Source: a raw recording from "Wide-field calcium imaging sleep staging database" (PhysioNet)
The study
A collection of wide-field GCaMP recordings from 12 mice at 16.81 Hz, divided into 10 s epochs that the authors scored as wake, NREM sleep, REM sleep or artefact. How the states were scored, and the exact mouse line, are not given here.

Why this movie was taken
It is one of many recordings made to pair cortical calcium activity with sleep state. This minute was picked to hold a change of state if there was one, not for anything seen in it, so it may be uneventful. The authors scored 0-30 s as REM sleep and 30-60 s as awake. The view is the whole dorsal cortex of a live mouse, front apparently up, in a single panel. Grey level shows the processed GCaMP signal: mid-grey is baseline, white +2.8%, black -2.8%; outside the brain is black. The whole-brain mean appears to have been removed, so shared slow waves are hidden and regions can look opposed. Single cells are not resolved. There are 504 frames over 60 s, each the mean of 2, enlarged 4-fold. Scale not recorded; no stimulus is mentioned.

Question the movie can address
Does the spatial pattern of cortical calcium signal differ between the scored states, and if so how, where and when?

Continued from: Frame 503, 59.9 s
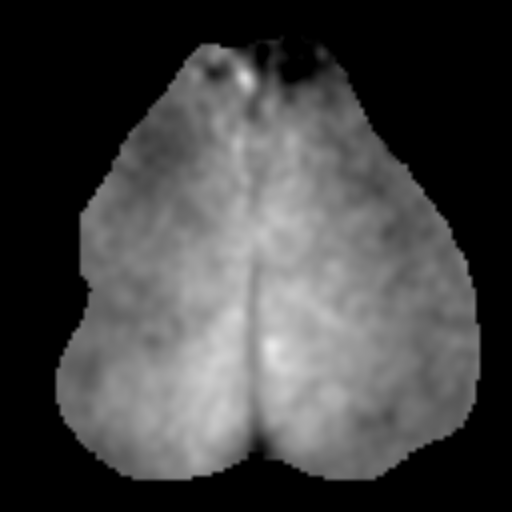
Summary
Mouse cortex is a set of areas coupled by callosal, long-range and thalamic connections and biased by brainstem and basal forebrain modulators. GCaMP reports their pooled calcium, here relative to a brain-wide mean that appears removed. In scored REM, activity kept changing: visual cortex climbed to about 1.5% by 9 s, and two bursts (about 13-15 s and 17.5-20 s) joined visual, motor and anterior somatosensory cortex. Medial motor cortex kept rising as visual cortex faded and led, near 1.5%, until about 26.5 s. Lateral somatosensory cortex then fell on both sides. Parietal cortex, already rising slowly from 22 s, climbed steeply with retrosplenial and medial visual cortex through the scored boundary at 30 s. Posteromedial cortex dominated scored wake, peaking near 41.5-43 s, with a brief withdrawal at 45.8 s and a milder one at 51.5 s. Sensorimotor cortex dropped at 35.8 and 47.2 s. By 59.2-59.9 s medial motor cortex was again modestly active. Matched hemispheres suggest shared drive; its source was not measured.

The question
Partly. The map differs in tendency: medial motor and anterior somatosensory cortex lead late in scored REM (20.3 s), whereas parietal, retrosplenial and medial visual cortex lead through scored wake (35.8, 47.2 s). Averaged over 10 s epochs, medial motor cortex goes from about 1.3% in the last REM epoch to near 0 after 40 s, and parietal cortex from 0.5% to 1.6%. The change starts around 26.5-28 s and crosses 30 s gradually, so the 10 s scoring cannot place waking precisely. Neither map is fixed by state: visual cortex leads early REM (by 9 s) with only a weak motor excess, and at 59.9 s medial motor cortex is active in scored wake.

The direction does not generalise. A REM-to-wake minute from a second mouse in this collection shows posteromedial cortex high early in REM and low in wake, two wake-dominated minutes from this same mouse lack the posteromedial excess, and in another study retrosplenial cortex was most active in REM and motor cortex in wake (PMC9653484). With one transition, no behaviour shown and the mean apparently removed, the movie cannot show that state caused the difference, or give absolute activity levels.

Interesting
1. Sensorimotor cortex falls repeatedly as the midline sinus and frontal pole brighten (about 28, 35.8 and 47.2 s, weakly near 57.9 s). Frontal pole, sinus and lateral rims largely share one time course, so these could be losses of shared cortical drive seen through mean removal, or movement with a fall in venous blood, which occurs when mice begin to run (PMC11931294). Moderately sure it recurs; unsure it is neuronal. Test: restore the mean, correct for haemoglobin, and record pupil, whisking and EMG.

2. Two REM bursts about 4.5 s apart share a pattern: visual and motor cortex rise together, a lateral band joins them in one hemisphere, and visual cortex subsides while medial motor cortex holds or gains. They could be phasic REM events or microarousals; phasic REM elsewhere recruits retrosplenial cortex strongly (PMC9653484), which stayed relatively low here. Low to moderate confidence, from two examples. Test: align many bursts to eye movements, EMG and hippocampal theta.

3. Two compact lows come and go. One lies along a vein, from about 4 to 25 s with a gap around the second burst; the other, in the opposite hemisphere, appears at about 10-16 s and returns at the same site at about 31-35 s, in scored wake. Local blood-volume change is likely, since sleep alters cerebral blood volume in other mice (PMC7758068), but recurrence across the boundary argues against a simple link to REM. Test: image haemoglobin reflectance, or use a calcium-insensitive fluorophore.

